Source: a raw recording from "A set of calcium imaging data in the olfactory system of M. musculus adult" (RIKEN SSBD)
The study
In vivo two-photon GCaMP imaging of sensory neuron cell bodies, their axon terminals in olfactory bulb glomeruli, and mitral/tufted cells. It compares activity during nasal airflow (natural breathing, artificial sniffing or continuous flow) and during odors at several dilutions.

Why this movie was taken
It is one trial of an odor series, not chosen for what it shows. A living, tracheotomized mouse; mitral/tufted cells expressing GCaMP3 (brighter when calcium rises), probably dendrites in glomeruli (inferred). Odor: octylamine 1:100 (inferred from the label), lasting 12 s; onset about 55 s is inferred from signals in sampled trials, so the end would be near 67 s. Artificial sniffing, one cycle per 0.6 s (inferred). Both panels show the same 509 x 24 µm strip. Top: fluorescence, lightly smoothed. Bottom: dF/F against the 48-53 s mean, 4 µm blur: black no change, red +30%, yellow +80%, white +150% or more, blue -25%, cyan -50%. 264 frames, 0.106 s apart, each the mean of 3 scans, cover 48.0-75.9 s of 81 s. No motion or bleaching correction, so movement or focus drift can mimic signal; detector offset is not subtracted.

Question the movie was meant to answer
Does calcium in mitral/tufted cells change around the odor exposure, and if so where, when and in which direction?

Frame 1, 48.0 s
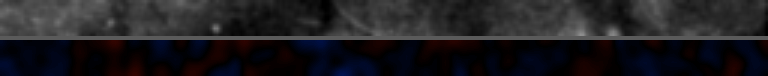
The mitral and tufted cells of the olfactory bulb are at rest, their calcium close to its pre-odor mean. The faint rises and dips in dF/F are small, patchy and not confined to any one structure, as expected from scan noise plus perhaps some ongoing activity; a single frame cannot separate these.

The resting GCaMP3 signal fills broad patches of diffuse neuropil, probably the apical dendritic tufts of these cells inside glomeruli. The darker gaps between them may be blood vessels or the borders where unlabelled periglomerular cells lie. A thin curved process and a few compact bright spots are probably a dendrite and either small cell profiles or dendrites cut in cross-section.

In the bulb generally, sensory axons carrying the same receptor converge on a glomerulus and release glutamate onto these tufts. Calcium then enters through glutamate receptors and voltage-gated channels, while local interneurons restrain both the axon terminals and the tufts. Sensory neurons can also respond to airflow pressure, so sniffing alone may pace the network.

The tracheotomy separates nasal airflow from breathing, letting the experiment impose sniffs. Octylamine will test whether odor excites some glomeruli, suppresses others through inhibition or loss of airflow-driven input, or does both.

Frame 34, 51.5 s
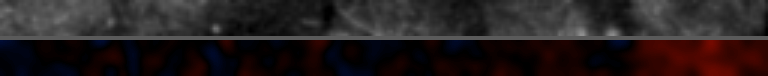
Two neighbouring glomerular territories pulse together at a steady rhythm before the inferred odor onset. The dendritic tufts in the patch past the pair of bright spots, at the end of the strip, and those in the next patch, across the dark gap, gain and lose calcium about every 0.6 s. They peak together near 48.5, 49.1, 49.7, 50.2, 50.9 and 51.5 s, with timing that differs by less than about 0.02 s on average. Each pulse measures about 13% from trough to peak. Single pulses differ in strength, the neighbour's being larger at 50.2 s and the strip-end patch's at 51.5 s. The remaining neuropil and the dark gap show almost no such rhythm.

Each pulse fills a whole patch and stops near its border, which supports the glomerular reading: tufts sharing one glomerulus are driven together. The period matches the inferred artificial sniff, so airflow through the nose is the likely pacemaker. In other mice, airflow without odor locks sensory axons and mitral and tufted cells to the sniff [PMC7378796], and it drives sensory axons in only about half of the glomeruli [PMC13116878]. That would explain why two territories pulse while their neighbours stay quiet.

Landmarks do not move in step with the pulses, so tissue movement is an unlikely cause.

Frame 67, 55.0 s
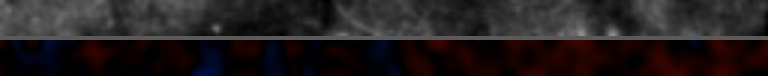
The same two glomerular territories keep pulsing together, and by 55.0 s no odor response is visible. Their tufts peak near 52.0, 52.7, 53.2, 53.8, 54.4 and 55.0 s, at the same 0.6 s spacing and with about the same 13% swing, while the cycle average stays at baseline. The far-end tufts, the tufts around the curved dendrite and the rest of the neuropil stay within a few percent of baseline.

No cycle is skipped and the two patches never drift apart in phase. Spontaneous bursting within separate glomeruli should do both, so this regularity favours a shared external drive, most simply the airflow of each artificial sniff. The sniff itself is not recorded, so the link rests on the matching period.

Falls within about 0.3 s are compatible with GCaMP3, whose signal decays in roughly 0.2 s in beating heart cells [PMC4630588]. The indicator probably still smooths the true calcium swing, so each sniff's input may be briefer and sharper than it looks.

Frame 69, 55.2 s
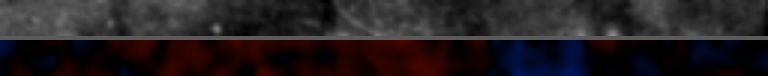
The glomerular territories are at the edge of an odor response, but only a faint sign of it shows yet. The tufts around the curved dendrite, quiet until now, rise coherently to about +5%, which may be the first sensory volley carrying octylamine reaching them.

The neighbouring patch falls from just above baseline to about -4%, and the strip-end patch slips from about +4% to about -1%. Their last shared peak was near 55.0 s and their rhythm repeats every 0.6 s, so both are descending into the ordinary trough of the airflow pulse. The size matches their earlier troughs, so nothing here calls for odor-evoked inhibition.

A rise of 5% in one frame is small, but it fills the patch around the dendrite and is larger than that territory's fluctuations since 48.0 s, which stayed within about 3%.

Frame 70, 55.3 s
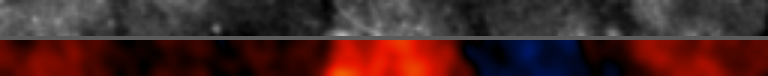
The odor response begins here: the tufts in the glomerular territory around the curved dendrite, only faintly raised at 55.2 s, jump to about +30% within about 0.1 s. Calcium climbs across the whole patch at once, brightening the neuropil itself, and exceeds every earlier airflow pulse. Such a steep, shared rise fits a synchronous glutamate volley from sensory axons, probably on the first sniff carrying octylamine, amplified by excitation among tufts of the same glomerulus.

The territories at both ends of the strip rise more weakly, by about 12-15%, while much of the neuropil between the curved dendrite and the far end barely changes, so the input looks graded or staggered between glomeruli. The strip-end patch rises just when its airflow rhythm would put it in a trough, so the odor has probably already overridden that rhythm there.

The neighbouring patch stays about 4% below baseline, as expected for the trough of its airflow pulse. Its tufts have simply not been reached yet, and suppression is not needed to explain the low. The compact bright spots keep their contrast, so a focus shift does not explain the rise.

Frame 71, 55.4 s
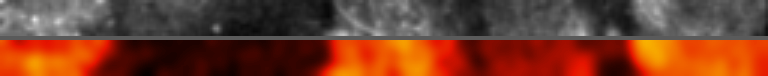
The odor response spreads from one glomerular territory to several, with staggered timing. The tufts at both ends of the strip, only weakly raised at 55.3 s, jump to about +45% by 55.4 s and match the territory around the curved dendrite, which led and is now climbing more gradually.

The lead is somewhat less than 0.1 s and probably reflects when each glomerulus's sensory axons reach threshold, or when its tufts escape local inhibition. In other mouse bulb recordings, odor-evoked onset spans about 150 ms and depends mainly on the glomerulus [PMC6397951], so delays of this size are ordinary. Neuropil between the curved dendrite and the far end stays near baseline, and the rises stop at sharp borders, so a general focus or brightness shift is unlikely.

The neighbouring patch climbs out of the trough of its airflow pulse to about +20% and so joins last, nearly 0.15 s after the leader. The low before its rise was part of that rhythm, so the odor appears only to excite it here, with a longer delay.

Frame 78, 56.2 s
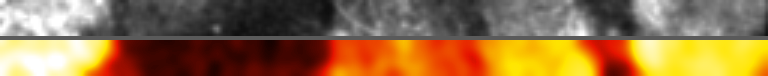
The odor response now comes in two waves, and the glomerular territories keep their order. The tufts around the curved dendrite, near their first peak at 55.4 s, fall from about +47% to +21% at 55.9 s, then climb again to about +54% at 56.1 s. The strip-end tufts dip and peak again at 56.2 s, and those in the neighbouring patch follow at about 56.3 s or just before. The waves are 0.6-0.7 s apart and continue the timing of the pre-odor pulses, so each sniff probably delivers a fresh glutamate volley, now made far larger by octylamine.

Gain differs between glomeruli. The far-end tufts barely relax and build to about +130%, brightest spots near +150%, probably because strong input outlasts the sniff and calcium summates under GCaMP3's decay. The early-leading territory falls back more fully, perhaps through briefer drive or stronger periglomerular inhibition. The neighbouring patch, until just now pulsing around baseline, exceeds +70%. Neuropil between the curved dendrite and the far end reaches only about +10%, evenly enough that it could be out-of-focus light.

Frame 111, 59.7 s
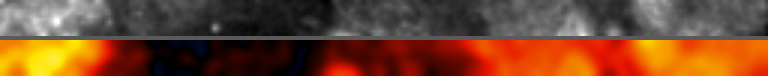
The mitral and tufted tufts are losing calcium although octylamine should, by the inferred timing, still be present, so the response adapts while every active territory keeps pulsing about once per 0.6 s. Averaged over cycles, the far-end tufts sink from about +130% to about +70% by 59.7 s. The strip-end and neighbouring patches settle near +45-50%, with swings of 20-25% on each cycle, about twice their pre-odor pulses. The early-leading territory around the curved dendrite falls furthest in proportion, to about +10%, and its pulses peak about 0.15 s before the others'. The early lead is thus repeated on every cycle: this glomerulus probably gets its input earlier in each sniff.

Bleaching should not give such different declines, and the seconds-long decay outlasts GCaMP3's own kinetics. In mice imaged after a 30 s odor, fading of glomerular responses arose mainly in the sensory neurons rather than at their synapses [PMC4585128], so desensitization in the nose is a strong candidate. Feedback onto axon terminals and periglomerular inhibition could add to it, and this movie cannot separate them.

Neuropil between the curved dendrite and far end stays within a few percent of baseline, so no lateral suppression is evident there.

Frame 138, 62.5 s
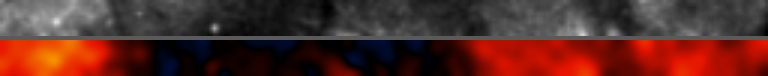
The odor response keeps weakening but splits by glomerulus: the tufts of the early-leading territory around the curved dendrite fade out, while three territories keep answering every sniff-length cycle. Around that dendrite, pulses of about +10% still appear at 60.3 and 60.8 s, then shrink, and the average reaches baseline by about 62 s. Its border profile fades more slowly and is still slightly raised. The shallow negative patches there are too small and brief to establish suppression.

The far-end tufts average about +45-50% by 62.5 s and the strip-end and neighbouring patches about +40%. All three rise and fall together about every 0.6 s, near 60.4, 61.0, 61.6 and 62.2 s, with swings of 20-25% in the two neighbouring patches and about 13% at the far end. This shared timing is the same coupling the two patches had before odor, now spread to the far end, so a common input, probably the sniff, times all of them on top of adaptation. The quiet neuropil does not follow, which argues against a general brightness change or movement.

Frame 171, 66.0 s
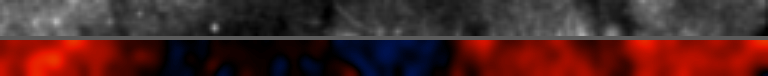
Calcium in the tufts around the curved dendrite moves from no response to a shallow but lasting deficit, while the active glomeruli keep adapting under odor. From about 62.9 s that territory is slightly below baseline at most moments, and by 65-66 s it averages -2 to -3%, the dip filling much of the patch and stopping near its borders. This persistence strengthens the case for suppression. Where both were imaged in mice, falls in mitral and tufted calcium nearly always came with falls in glutamate release [PMC8059884], so reduced sensory drive is at least as likely as direct inhibition. The deficit is tiny, and the field has slid by up to about 1 µm since odor onset, so drift could still account for it.

The far-end tufts sink from about +45% to +30%. The strip-end and neighbouring patches keep pulsing in step about every 0.6 s, with swings near 20%, as their cycle averages fall from about +40% to the mid-20s. The strip-end patch holds up slightly better toward 66 s. Their alternation within a cycle is the sniff-length pulse itself, not a loss of coupling. Octylamine should still be present, so this is not yet offset.

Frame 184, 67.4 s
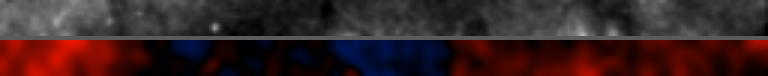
The strip-end and neighbouring glomerular territories pulse together as they have throughout, then the strip-end patch drops unusually low near the inferred odor end. Their tufts peak near 66.5 s and again at 67.0 s, with a trough at about 66.7 s, continuing the 0.6 s rhythm seen before and during odor. The strip-end tufts swing higher, to nearly +40%, against +25-30% next door. At 67.4 s both patches stand at about +8%. For the neighbour this is an ordinary trough, but for the strip-end tufts it is only half the level of the 66.7 s trough, so they may be losing their odor drive first, unless this is simply one deep trough.

The far-end tufts slide from about +29% to +20% and now pulse by only a few percent. The bright spot in the dark gap between the two patches does not brighten with their peaks, which argues against sniff-linked tissue movement. The spot that does follow lies inside the neighbouring patch and shares its activity.

The territory around the curved dendrite stays about 4% below baseline through both pulses, so its deficit outlasts single sniffs.

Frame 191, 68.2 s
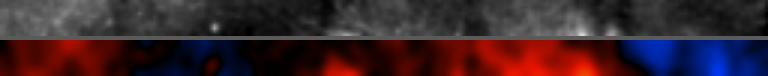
The glomerular territories reorganize in opposite directions within a second of the inferred odor end, so this is probably the offset response. The strip-end tufts stop pulsing: the peak due near 67.6 s never comes, and calcium falls smoothly from about +8% at 67.4 s through baseline by 67.6 s to about -12% by 68.2 s, filling the patch. Detector offset is not removed, so the true deficit may be larger. Losing the odor alone should return these tufts to their airflow pulses, but here the pulses vanish too. Reduced sensory axon release, post-odor inhibition or mitral and tufted cell afterhyperpolarization could do this.

The neighbouring patch keeps pulsing, with peaks at 67.6 and 68.2 s around a trough at 67.9 s. Sniff drive therefore probably continues, and the two patches have uncoupled for the first time.

Around the curved dendrite, the deficit lifts from 67.7 s and reaches about +8% by 68.0 s. Such reversal weakens bleaching as its cause and suits release from odor-evoked suppression, though the dendrite and border profile brighten too. The far-end tufts simply keep decaying, to about +14%.

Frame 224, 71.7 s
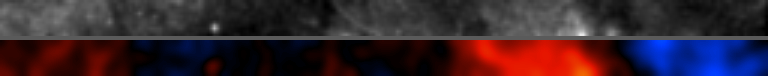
The post-odor state has two adjacent glomerular territories moving in opposite directions. The strip-end tufts deepen to about -17% and lie flat, within the same sharp border: the 13% airflow pulses they had before odor are gone. Sniffing has probably not stopped, because the neighbouring patch and the territory around the curved dendrite still pulse. The strip-end glomerulus has therefore lost its response to airflow as well as to odor, through less responsive sensory axons, reduced release or prolonged inhibition.

The neighbouring patch, after sinking to about +12% at 68.5 s, climbs slowly to a cycle average near +26% by 70-71.7 s. Its pulses are only 6-8%, weaker than before odor, so this is mostly a sustained rise. Release from inhibition, lingering octylamine or recurrent tuft excitation could cause it. In awake mice, mitral and tufted glomeruli take on lasting patterns after odor that oppose those during it [PMC13066794], which may be related.

Around the curved dendrite, the positive turn peaks near +12% at 68.5 s and fades to about +3%, still with small 0.6 s pulses. These now come about half a cycle away from their timing under odor. The far-end tufts relax to roughly +8%, consistent with odor drive ending.

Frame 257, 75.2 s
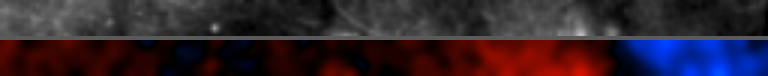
The two adjacent glomerular territories remain in opposite states about 8 s after the inferred odor end, but only the activated one is relaxing. The neighbouring patch holds a cycle average near +26% until about 73.3 s, then wanes to about +20% and to roughly +15% by 75.2 s. Through all of this it keeps pulsing by about 10%, so the dips near 73.5 and 74.8 s are troughs on a slow decline. The pulses have slipped about 0.2 s later in the cycle than before and during odor. Weaker input reaching threshold later, or altered local inhibition, could produce that delay.

The strip-end tufts stay near -17%, with no pulses, no recovery and an unchanged border. A deficit this long makes afterhyperpolarization alone less likely. It favours sensory axons that stay unresponsive to airflow or release less, or prolonged inhibition. Since the neighbour and the curved-dendrite territory still pulse, a stopped sniff does not explain the silence, and a shared tilt explains the pair poorly.

The far-end tufts hold a residue near +6%, and the curved-dendrite territory stays a few percent above baseline. Octylamine therefore probably evoked glomerulus-specific excitation, adaptation and delayed suppression, without full recovery here.

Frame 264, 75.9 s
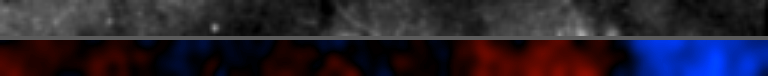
The activated patch still pulses at close to the inferred sniff rate, while the strip-end tufts beside it stay suppressed and do not follow. The patch's calcium falls from about +16% at 75.2 s to about +6% at 75.4 s, returns to nearly +20% by 75.7 s and subsides to about +10% by 75.9 s. This cycle's crest is well below the near +30% crests of 71.7 s, so the patch is genuinely waning, not merely caught in a trough.

Airflow-driven glutamate release probably sustains this rhythm. A fall within about 0.3 s is within reach of GCaMP3, and neither the sharpness of the curved dendrite nor the spots outside the patch follow the pulse, so periodic focus movement is an unlikely source.

The strip-end deficit holds at -18 to -20% through the whole cycle, as if airflow input were blocked or too weak there. Slow drift could add to its depth but would not remove its pulses. Far-end tufts keep a small residue and the remaining neuropil only flickers, so recovery is still incomplete as the recording shown ends.

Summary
Mitral and tufted cells extend dendritic tufts into glomeruli, where sensory axons excite them and local interneurons restrain them. From 48.0 to 55.0 s, two neighbouring territories (probably glomeruli) pulse in step every 0.6 s by about 13%, most simply because each artificial sniff drives their sensory axons with air alone. At 55.2-55.4 s calcium rises steeply, first around the curved dendrite, then less than 0.1 s later at both strip ends, and last in the neighbouring patch. The second wave, at 56.0-56.3 s, takes the far-end tufts to about +130%, and every active territory then pulses at the same 0.6 s period.

The response adapts at different rates. The early leader is at baseline by about 62 s and 2-4% below it by 65-67 s, while the far-end tufts still hold +25-30% at 66 s. After the inferred odor end, the strip-end tufts stop pulsing and fall to about -12% by 68.2 s and -17 to -20% later. Their neighbour keeps pulsing, rises again to about +26% at 70-73 s and wanes to about +10-15% by 75.9 s, and the early leader briefly rebounds to about +12%. Recovery is incomplete.

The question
Yes for change, place, time and direction; less so for cause. Four territories rise near the inferred odor onset, while the neuropil between the curved dendrite and the far end reaches only about +10%. Afterwards one territory falls clearly below baseline. Three other trials of the same odor repeat the in-step pulses, the order of onset, the adaptation, the strip-end silence and the neighbour's late rise, which argues against chance drift. In all four, the first rise comes about 0.2 s after the last airflow peak, although its absolute time varies by about 0.4 s, so the response is locked to the rhythm. Landmarks do not move with the pulses, and the quiet neuropil and dark gap do not share them. The early leader's dip is small, though it recurs in every trial. Sniff and odor times are inferred and no blank trial is available, so octylamine and sniffing as causes are likely but unproven.

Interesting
1. The strip-end territory loses both its odor response and its airflow pulses after odor, and stays silent for at least 8 s while neighbours still pulse. Every trial starts with its pulses intact, so the silence is reversible. Falls in mitral and tufted calcium usually accompany reduced glutamate release [PMC8059884], so desensitized or silenced sensory axons are a leading idea. High confidence in the silence, low in its cause. Test: image sensory axons or glutamate there, and follow recovery for a minute.

2. Timing within the 0.6 s cycle carries a glomerular signature. The early leader peaks about 0.15 s before the others under odor, then about half a cycle away from that timing afterwards. The neighbour keeps its timing through odor but slips about 0.2 s later by 73-75 s. Three trials checked for this, including this one, show the same shifts. Moderate confidence, since post-odor pulses are small. Test: record airflow, vary sniff rate, and measure phase trial by trial.

3. The first territory to respond is also the first to adapt, then dips and rebounds near 68 s, and the neighbour shows a delayed second rise. Both may reflect release from odor-evoked inhibition, and lasting inverted patterns after odor are known in mouse glomeruli [PMC13066794]. Low to moderate confidence: the dip is only 2-4%. Test: repeat concentrations with sensory axon imaging and local GABA receptor block.

